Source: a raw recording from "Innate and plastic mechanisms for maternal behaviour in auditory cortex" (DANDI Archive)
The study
The authors image calcium in excitatory or inhibitory neurons of the auditory cortex of female mice while playing pure tones, recorded pup distress calls, or calls morphed to be faster or slower. Virgin females are recorded before and during co-housing with a mother and litter, to ask how much sensitivity to pup calls is innate and how experience and oxytocin shape it.

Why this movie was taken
It samples a co-housed virgin (C57BL/6) when she had just begun to retrieve pups, during calls with changed intervals between syllables. Sound times are not stored, so no change can be tied to a particular call. In vivo two-photon imaging of a calcium indicator (unnamed) in excitatory neurons; a cell brightens as calcium rises with firing. One grey panel, about 3.9 frames per second, 59.14 s, cut from a longer recording (raw frames 264-497 of 2020). Each frame is a running mean of 3 (0.8 s), lightly smoothed, so brief events are blurred in time. Contrast is fixed; motion and bleaching are not corrected. Scale and orientation are unknown. The clip was not chosen for its content and may be uneventful.

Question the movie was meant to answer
Which excitatory cells, if any, change in brightness during playback of tempo-morphed pup calls, when, and for how long?

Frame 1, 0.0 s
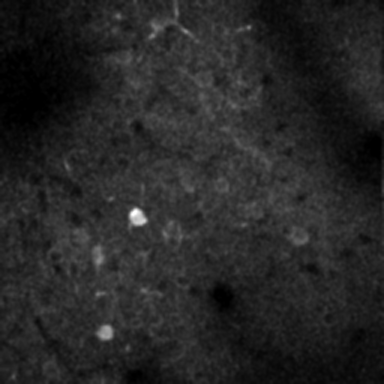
Excitatory neurons of the auditory cortex sit here in a dense weave of dendrites and axons, and a calcium indicator in them reports firing. Spikes open voltage-gated calcium channels, calcium enters and binds the indicator, and pumps and buffers then clear it; in other cortical recordings a somatic transient lasts from under a second to a few seconds. Firing to sound is expected to be sparse: in awake rat auditory cortex a sound strongly drives fewer than 5% of neurons at any instant, and local inhibition may contribute to this (PMC2214813). The experiment asks whether pup calls with altered syllable timing still drive these cells in a virgin just beginning to retrieve, when co-housing and oxytocin may be reshaping that balance.

At this moment most of the population looks quiet: several somata are faint rings, the indicator lying in cytoplasm around a darker nucleus, within dim neuropil. Two compact somata are far brighter and filled throughout, and an elongated cell near them is intermediate. One frame cannot tell whether they are firing; filled nuclei more often mean heavy indicator expression or poor health, so they may be bright at rest. A branching process, probably dendritic, crosses the plane at one edge. The broad dark areas are probably blood vessels, in the plane or shadowing it from above, where activity would be missed.

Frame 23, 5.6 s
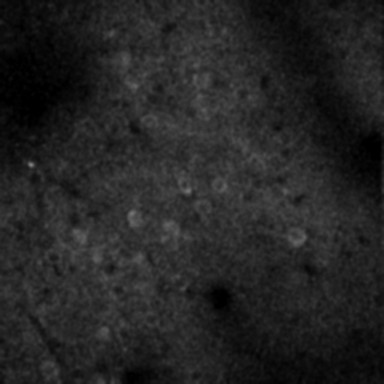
The two brightest neurons are clearing calcium after firing that began before the clip. Both somata dim steadily together and by 5.6 s are only slightly brighter than their neighbours. The elongated cell fades sooner, mostly by about 2 s. I earlier suggested the bright pair might be bright at rest; their decline makes a burst of spikes more likely, with pumps and buffers then lowering calcium and the indicator slowly releasing it. The upper soma now shows a darker interior, which weakens the idea of a filled, unhealthy nucleus.

Thin processes act on a shorter scale. The branched one is largely gone by 1 s, and another lights up below the active somata near 1.8 s, then fades over a few seconds. These are probably dendrites carrying local or back-propagating spikes, though their parent cells are unknown.

Several ring-shaped somata look slightly clearer, perhaps from a small focus shift, so I would not call them responses. Without sound times, the shared decay cannot be linked to a call.

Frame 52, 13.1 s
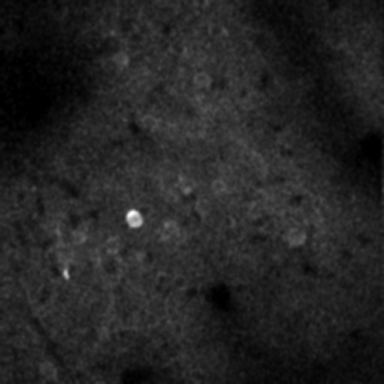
One excitatory neuron fires a strong burst while most of its neighbours stay quiet. It is the upper of the earlier bright pair, in the same place. Its soma keeps dimming until about 9 s and is still near background at 10.5 s, then is by far the brightest cell at 11.8 s. At 13.1 s it remains bright but has dimmed somewhat. A fast rise and slow fall fit spikes rapidly admitting calcium, then slower clearance and release from the indicator. The bright rim around a dimmer centre places most of the signal in cytoplasm, further weakening my early suggestion of a filled, unhealthy nucleus.

Two short neurites near the round vessel flash at about 10.8 to 11.3 s, just as the soma begins to rise and with the tissue still, so local calcium signals explain them better than refocusing. A short process to one side, with a faint thread leading to it, rises more slowly, peaks near 12.3 s and persists at 13.1 s. It is probably a dendrite of another active cell, since no link to the soma is visible. One nearby ring-shaped soma brightens slightly, too weakly to call a response. Such sparse firing could be call-evoked or spontaneous.

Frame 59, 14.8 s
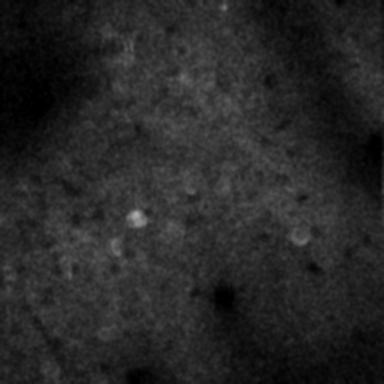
The active neuron is clearing the calcium from its burst. Its soma dims steadily from 13.1 to about 13.8 s while its neighbours stay in focus and unchanged, so this part of the decline fits extrusion and buffering with no strong new burst. The short process to one side fades faster and is nearly gone by 14.3 s, as expected of a thin, probably dendritic, branch with a large surface for pumps relative to its volume.

From about 14.3 s the tissue itself shifts: vessels and somata slide together, several ring-shaped cells blur away, and the active soma looks broader and patchier. The brain has probably moved in depth as well as sideways, perhaps because the mouse moved. The crescent-shaped soma that appears near the active cell, and the clearer ring farther off, may therefore be newly in focus rather than firing. The active cell's later dimming is equally uncertain.

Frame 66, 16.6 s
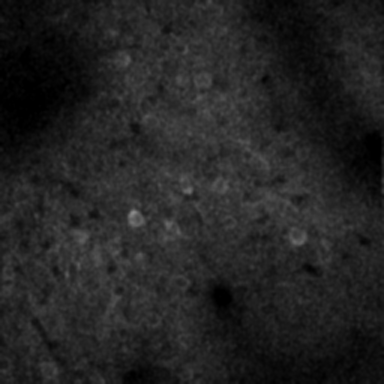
The active neuron is still clearing calcium about five seconds after its burst. As the tissue settles, its soma again shows a brighter cytoplasmic rim around a dimmer nucleus, fainter than at 14.8 s but still the brightest cell. No rise interrupts the decline, so there is no sign of a second strong burst, although changing depth makes the decay rate unreliable.

The other changes mostly fit the cortex moving back through the imaging plane. The crescent-shaped soma beside the active cell fades by about 15.9 s as several ring-shaped somata reappear across the field, supporting the view that it had come into focus rather than fired. Between about 15.4 and 15.9 s, small bright points and a thin process appear near the vessel, then largely vanish. These are probably neurites crossed at a passing depth, though brief dendritic or axonal calcium signals cannot be excluded. A small soma with one bright edge looks clearer by 16.1 s, but again refocusing could explain it.

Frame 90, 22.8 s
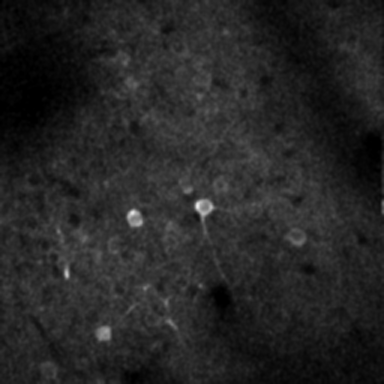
Excitatory neurons now fire in two waves, with different cells taking part. By 17.7 s the lower of the two somata that were bright at the start is very bright again; it peaks near 18.2 s, with thin processes radiating from it as expected of dendrites filled by its spikes. Short neurites light up near the vessel and to one side at the same time. The soma then dims over about three seconds as calcium is cleared, while the thin processes fade to near background by 20.7 s.

The vessel neurites relight first, by 21.2 to 21.5 s, and the original active neuron, almost back to baseline at 20.7 s, fires again by 21.8 s. By 22.8 s another soma, only a faint ring since 18.7 s, brightens sharply along with a process running from it toward the vessel. This is probably a dendrite filling with calcium from back-propagating spikes, though an axon is possible. The first-wave soma also rises again, to less than half its earlier peak.

The tissue stays still from about 18 s and a steady ring-shaped soma nearby argues against refocusing, so the same neurites lighting twice probably reports calcium. They are not the points I saw before 16.6 s. Shared input, from calls or spontaneous network activity, could group this firing.

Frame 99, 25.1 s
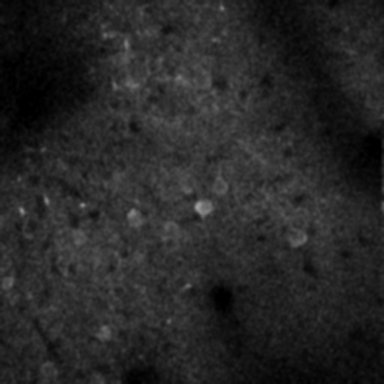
The second wave of firing ends at different times in different neurons. The original active cell and the first-wave soma are already dimming by 23.0 to 23.6 s, while the soma with the process toward the vessel keeps brightening until about 23.6 s. Its calcium entry therefore outlasts clearance for longer, probably because its spikes came later or continued. The neurites near the vessel also fade unevenly: one segment strengthens briefly at 23.0 s as another weakens, which suggests separate calcium signals.

From about 24.1 s the tissue shifts, so the rest of the decline mixes calcium clearance with a changing depth. The long process shrinks to a stub while its soma stays bright, then the soma's dark centre fills in by 25.1 s, as expected if the plane left the nucleus. The teardrop-shaped soma beside it, with a thin process, and the scattered bright points elsewhere probably came into focus too, although brief neurite signals remain possible. No soma shows a convincing new burst.

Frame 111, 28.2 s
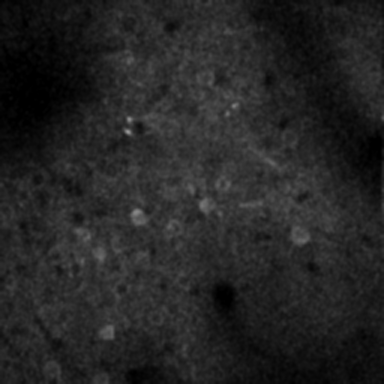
The late-firing neuron, the one with the process toward the vessel, is returning toward rest, though not in a smooth decline. Its soma dims until 26.1 s, recovers partly with its process at 26.6 to 27.4 s, then fades by 28.2 s. The original active neuron recovers with it: after a small rise near 25.9 s it brightens again at 26.9 to 27.4 s, then dims slightly, ending as the stronger of the two. A short neurite to one side flashes over the same half second. The tissue barely slides during this recovery and nearby ring-shaped somata do not brighten, so a few extra spikes in both cells are more likely than refocusing, although those rings sharpen slightly and some depth change may add to the rise.

Between 27.6 and 28.2 s the tissue does shift, and paired bright points, a long oblique process and a short neurite beside the late-firing cell become distinct. Ring-shaped somata sharpen and the late-firing soma loses its stub at the same time, so much of this is probably refocusing. The points are bright enough that calcium in active dendrites or axons remains possible. No soma shows a strong new burst.

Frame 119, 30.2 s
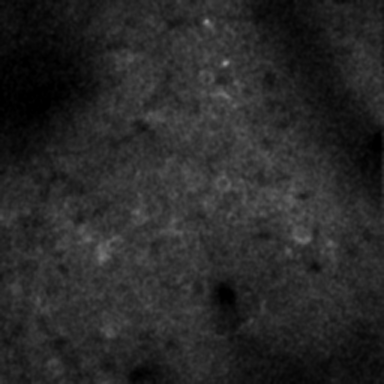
The cortex is moving through the imaging plane again, and the two recently brightest neurons drop out of the active picture. The late-firing soma and the stronger one to its side dim together from 28.4 s, and by 30.2 s the first is lost in neuropil and the second is a faint patch. Calcium clearance probably contributes, because the ring-shaped neighbour that blurs from 28.9 s is sharp again at 30.2 s without the late-firing soma returning. However, the small vessel now appears as an oblique streak, so the plane has not fully returned.

The paired points beside that vessel fade as its outline changes, which favours neurites leaving focus. The short neurite peaks near 28.9 s and is almost gone by 29.4 s. A soma beyond the teardrop cell appears by 28.9 s and fades by 30.0 s, while new points and a short process emerge elsewhere from about 29.2 s. Brief calcium signals could explain these, but refocusing is at least as likely, so I would not call any of them a burst.

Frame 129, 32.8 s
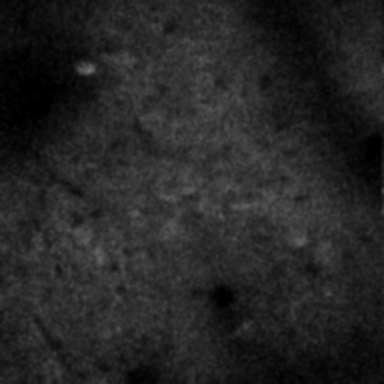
Most excitatory neurons show no clear burst, but one soma beside the large vessel may be active. It is unseen at 30.2 s, only a faint smear at 31.5 s, then the brightest cell from 32.0 s, and it holds that level through 32.8 s. Spikes could have loaded it with calcium that it has not yet begun to clear. However, the cortex changes depth over the same interval: new thin, dark capillary segments appear, and the central ring-shaped soma blurs at 31.0 s, returns at 31.5 s and is lost from 32.0 s. This soma may therefore have entered the plane already bright.

A smaller soma on the same side, nearer the formerly strong cell, brightens at 31.5 to 32.0 s and fades by 32.8 s; the same doubt applies. The formerly strong cell stays a faint patch, with no sign of renewed firing. The bright points seen at 30.2 s are nearly gone by 31.0 s, and short elongated segments replace the central ring at 32.8 s, probably neurites or cell edges at another depth.

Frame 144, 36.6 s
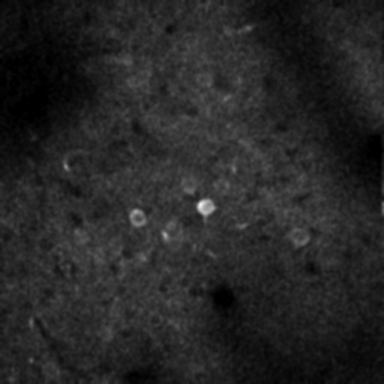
The late-firing neuron fires the clearest burst so far. Only a faint outline marks its soma at 33.3 s, yet by 34.1 s the soma is intensely bright, with one dendrite-like process reaching the small round vessel and another leaving its side. It is the same cell as before 28 s: it sits in the same place, with the same process toward the same vessel. Two neighbouring ring-shaped somata stay in view, so calcium entry explains the rise better than refocusing. Back-propagating spikes probably carried it into the dendrites. The processes fade from 34.8 s, leaving a proximal stub by 35.3 s, while the soma stays bright until 35.8 s and dims by 36.6 s. Thin branches probably clear faster, though a tilted plane may contribute.

The original active neuron, a faint ring at 34.8 s, brightens by 36.6 s and probably fires too. Nearby points and short neurites appear then, perhaps partly through refocusing. The soma beside the large vessel brightens a little further until 33.3 s, as the rings come back into view, then fades to a faint ring by 35.3 s. Its fall mixes clearance with the plane's return, so real activity there stays uncertain.

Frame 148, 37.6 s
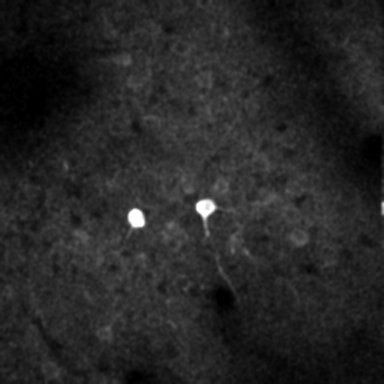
Two neighbouring excitatory neurons now fire strongly, one shortly after the other. The original active neuron, which I thought was probably firing at 36.6 s, goes from a moderate ring to display saturation by 37.1 s, and a thin process lights up from its base. This confirms a burst, though saturation hides its peak and makes the filled nucleus uninformative.

The cell that burst at 34.1 s is still dimming slightly at 36.9 s, then climbs until 37.6 s. A second volley has probably reloaded it before the first was cleared. Its proximal stub and side branch light up again, and so does a thread running to the round vessel, in line with the stub: the same dendrite, dipping out of the plane between them, filled by back-propagating spikes.

Other members of the earlier waves join in. The first-wave soma brightens weakly and briefly, peaking at 37.1 s, and the two neurites near the vessel flash at the same moment, at the sites where they lit at 17.7 and 21.5 s. The ring-shaped soma off to the side stays visible, but the one between the active pair fades, so some depth change contributes. Shared input reaching each cell's threshold at different times could stagger these onsets, but a direct connection cannot be tested here.

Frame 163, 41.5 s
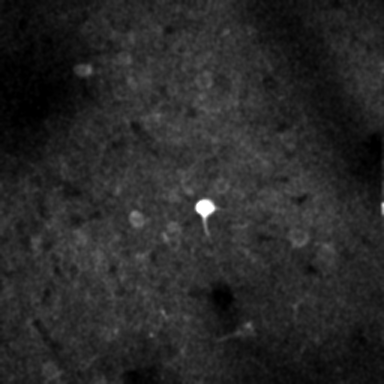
The two active excitatory neurons now part ways: one clears its calcium while the other is repeatedly reloaded. The neighbour that saturated at 37.1 s dims steadily to a modest ring by 41.5 s, and its thin basal process is almost gone by 38.4 s, so its spiking has probably stopped. The other soma keeps a saturated core throughout. The saturated area shrinks by nearly half between 38.4 and 39.4 s, as if calcium were starting to clear, then more than doubles by 40.2 s. Because the first cell keeps fading and the ring-shaped soma off to the side stays visible, renewed spiking explains this better than refocusing, though saturation hides its size.

The thread toward the round vessel fades by 39.4 s and returns faintly at 40.2 s with the soma. It nearly joins the stub at 38.9 and 40.2 s, strengthening the view that both are one dendrite carrying back-propagating spikes.

A separate thin neurite beside the active cell lights up around 38.4 to 38.9 s, then fades. At 41.5 s, a soma beside the large vessel and a process beyond the round one appear as the thread disappears; a depth shift or new activity could explain them.

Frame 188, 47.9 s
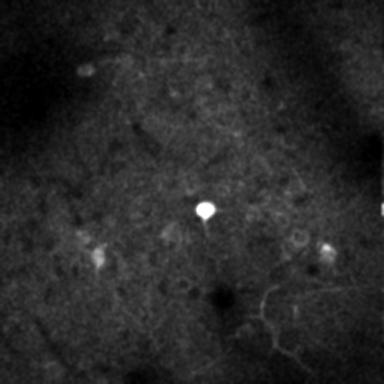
One excitatory neuron stays heavily loaded with calcium while its earlier partner fades into the neuropil by about 45.8 s. The active soma has kept a saturated core since about 37.4 s, more than ten seconds. Continued spiking probably keeps calcium entry ahead of clearance; slow release or poor calcium handling is less likely as the whole cause, because this same cell lost half its signal in about a second after its burst near 23.5 s. The signal also still rises: its dendrite toward the round vessel brightens from 42.5 s and runs unbroken from the soma at 44.5 s, and the side branch strengthens while nearby rings stay visible, so a further volley is likely. Both fade afterward.

The soma beside the large vessel stays bright for over five seconds, dipping near 43.8 s and peaking again near 46 s. Its return at the place where it shone before could be renewed firing or the plane drifting back to it. A soma beyond the ring-shaped cell, faint at 42.5 s, is bright from 45.8 s and stays so; with that ring still in view, it probably fired. Between 46.9 and 47.9 s the tissue shifts: the stub doubles, then dims, and dark round profiles appear. The ragged soma and long branching neurite seen at 47.9 s may therefore have entered focus rather than fired.

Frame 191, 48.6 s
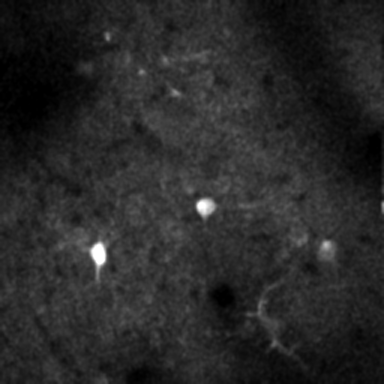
A different excitatory neuron probably fires now, while the long-loaded cell finally comes down. The ragged soma near the field's flank climbs from moderate to display saturation by 48.4 s. The process below it brightens over the same half second, as back-propagating spikes would cause. A rise this large makes firing more likely than my earlier refocusing reading, but does not settle it: the cortex is still changing depth, as the ring-shaped soma blurs and the dark round profiles beside the vessel vanish.

The long-saturated soma drops below saturation from 48.4 s and its dendrite shortens to a stub. Clearance may at last be outpacing calcium entry, but the same depth shift probably speeds the apparent fall. The soma beyond the ring dims too, with the same ambiguity.

The branching neurite stays visible, with short side projections that could be small branches or spines. A thin process beside the long-loaded cell and scattered points farther off also appear, probably at least partly through refocusing.

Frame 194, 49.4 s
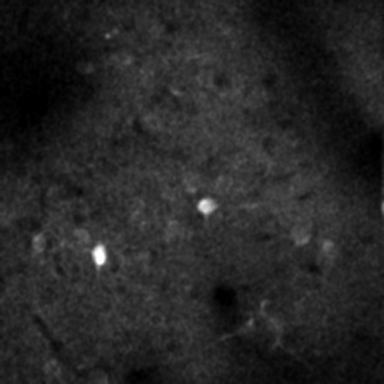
The neuron at the field's flank is probably past its peak calcium, and the long-loaded cell continues to come down. The flank soma is still saturated at its core, but the saturated area narrows and the process below it fades to a short stub by 49.4 s. A thin dendrite clearing before the soma would look like this. The long-loaded soma dims steadily, while the soma beyond the ring-shaped cell fades to a weak outline, with no sign of a new volley in either.

The cortex is still moving in depth, so these falls cannot be read as clearance rates. A dark, capillary-like segment sharpens near the flank, and faint somata emerge beside the flank cell, probably by refocusing. The branching neurite loses its upper arm by 48.9 s, then fades further as an oblique process appears toward the round vessel. The plane is probably cutting a different part of the same arbor, or another neurite, although local calcium signals remain possible.

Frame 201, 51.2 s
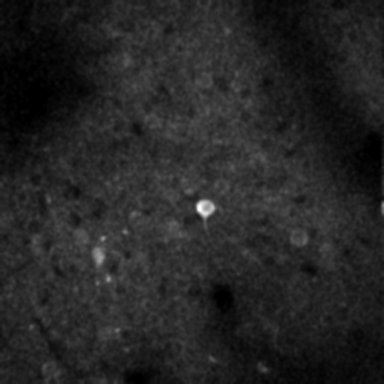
The flank neuron is clearing the calcium from its probable burst. Its soma falls smoothly from saturation at 49.4 s to clearly below it by 50.2 s, while the branching neurite and neighbouring somata remain in view. This stretch therefore fits extrusion and buffering without a strong new volley better than my earlier caution allowed. The soma keeps fading to 51.2 s, but a depth shift contributes after 50.2 s.

The long-loaded neuron stops falling at 50.2 s and regains about a third of its signal by 51.2 s, showing a bright cytoplasmic rim around a dimmer nucleus and a longer process below it. The ring-shaped cell off to the side sharpens at 50.7 s, so refocusing helps, but it has softened again by 51.2 s while the soma is still at its brightest. A small new volley is therefore at least as likely. The clearer nucleus makes an unhealthy, indicator-filled cell less likely, though calcium remains high.

A small soma farther out than the flank cell peaks near 49.9 s and fades by about 51 s; it could have fired or crossed the plane. The branching neurite and the thin process beside the long-loaded cell are largely lost by 50.7 s. Small points appear around the flank soma, probably neurites cut across, although local calcium signals remain possible.

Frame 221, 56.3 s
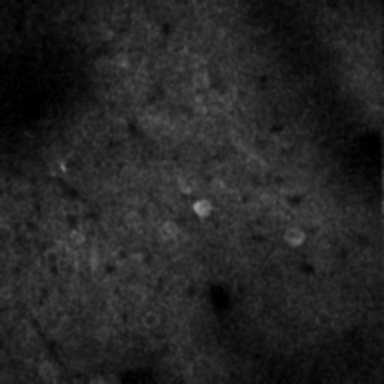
The long-loaded excitatory neuron fires again, then sheds most of its calcium. Its soma dips at 52.0 to 52.5 s, is back at display saturation by 53.0 s and peaks at 53.8 s as its process brightens. The ring-shaped cell off to the side stays visible, so a fresh volley fits better than refocusing, and my view at 48.6 s that this cell was finally coming down was premature. From 54.5 s the soma falls quickly and the process shrinks, with half the signal gone about 1.5 s after the peak. By 56.3 s the soma is dimmer than at any time since this cell began its bursts at 33.5 s, as expected if spiking stopped and clearance took over; the tissue is fairly steady until about 55 s, so depth explains at most the later part of the fall. This ability to unload argues further against lasting calcium overload.

The flank neuron fades into neuropil by about 54 s with no renewed burst. Several short neurites light up together at 53.0 s and vanish by 53.8 s; a beaded one near the flank cell peaks at 54.5 s, and a curved one beside a vessel at 55.6 s. Their separate timings suggest local axonal or dendritic signals, but passing depths could also reveal them.

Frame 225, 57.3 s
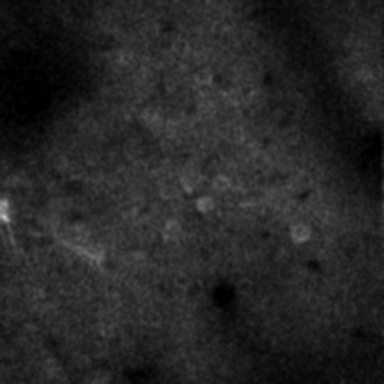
The long-loaded excitatory neuron keeps shedding calcium. Its soma dims steadily and by 57.3 s is no brighter than the ring-shaped cell off to the side. That cell stays visible despite brief motion blur, so clearance without a new strong volley probably explains much of the fall.

A soma at the very edge of the field, with a thin process below it, may be newly active. The process shows faintly at 56.8 s, the soma by 57.1 s, and the soma is the brightest cell at 57.3 s. However, the tissue slides sideways just then and could carry in a cell that was already bright.

A branching neurite beside faint somata emerges at 56.6 s, is clearest at 56.8 s and then softens, which would suit a brief dendritic calcium signal. A changing depth fits at least as well, because the dark oblique capillary and a small ring-shaped soma disappear while another ring appears beside the long-loaded cell.

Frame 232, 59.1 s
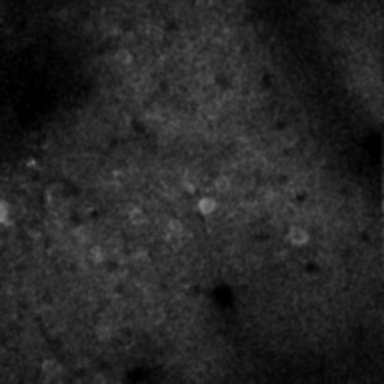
The neuron at the very edge of the field is probably clearing calcium after a burst. Its soma is bright through 57.9 s and then dims steadily to 59.1 s. Its thin process, longest at 57.6 s, is largely gone by 58.4 s, as expected if a dendrite empties before its soma. The tissue changes depth between 57.9 and 58.4 s, however: the branching neurite vanishes while a faint ring-shaped soma emerges beyond it. That loss favours refocusing for the neurite, and the edge cuts off part of this soma.

The long-loaded neuron stops dimming and about doubles its signal between 58.1 and 58.9 s, with a faint process below it by 58.6 to 58.9 s. A small new volley is likely, since the ring-shaped cell off to the side does not brighten, though re-centring could contribute. Bright points appearing at 58.4 s are probably neurites, active or newly in focus.

The clip thus ends with a few cells active, one repeatedly, among mostly quiet neighbours; without sound times, none can be called call-responsive.

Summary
Spikes admit calcium into these excitatory neurons, the indicator reports it, and pumps and buffers then lower it. A few cells did most of the firing among largely quiet neighbours. The upper bright neuron at 0.0 s (cell A) burst again near 11.8 and 22 s and saturated at 37.1 s. The neuron with a dendrite running to the round vessel (cell B) brightened by 22.8 s, burst again at 33.5 to 34.1 s, stayed loaded with repeated volleys until about 54 s, then unloaded. The lower bright cell at 0.0 s (cell C) is the first-wave soma at 17.7 s; it rose weakly again near 22.8 and 37.1 s. The flank neuron that saturated near 48.4 s lies where the elongated cell dimmed at the start. After unsaturated or final bursts the somata lost half their signal in about 1 to 2.5 s. B's dendrite brightened with its soma and generally faded first, as back-propagating spikes and faster clearance would predict. Cortical movement through the plane repeatedly mimicked or masked activity.

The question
The movie answers this partly. Cell A was bright for several seconds from about 11 s, about two seconds from 21.8 s, and roughly five seconds from 36.6 s. Cell B was active from about 22 to 25 s, rose slightly with A near 27 s, was at rest by about 30 s, then was bright from 33.5 to about 56 s. Cell C was bright from 17.5 to about 21 s. The flank cell rose by 48.4 s and was gone by about 54 s. Less certain, because the plane was moving, are a soma beside the large vessel (32 to 35 and 41.5 to 48 s), one beyond the ring-shaped cell (46 to 49 s) and an edge cell (57 to 59 s). Saturation, averaging and depth shifts limit these durations. Without sound times, the movie cannot show whether any change occurred because of a tempo-morphed call.

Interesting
1. Cell B stayed loaded for about 20 s, with rises near 37.6, 40.2, 44.5 and 53.8 s. Slow clearance alone is unlikely, since the same cell lost half its signal in about 1 s after 23.6 s and 1.5 s after 53.8 s. It was also active for much of another recording of this field. Persistent or repeated firing is the likelier cause; altered calcium handling is not excluded. Targeted patch recording during imaging, aligned to sound, would separate these.

2. Cells A and B became active close together near 22 and 37 s, but across the clip their rises coincided no more than expected by chance when one trace was shifted in time, and in another recording of the same field they did not coincide. A shared ensemble is therefore unproven for this pair. Testing many recordings, in silence and during calls, then photostimulating each cell, would help.

3. Two neurites near the vessel lit up at the same sites near 11.0, 17.9, 21.5, 22.5 and 37.1 s. Their rises followed those of cell C more closely than chance (r about 0.6), and C's processes reach toward them, so they may be its dendrites; but at 11.0 s they lit without C, so local dendritic signals or active axons are also possible. I am fairly confident that they report calcium, because the tissue was still during the first four events, but not of their parent cell. Fast volumetric imaging with a calcium-insensitive structural label would trace them.

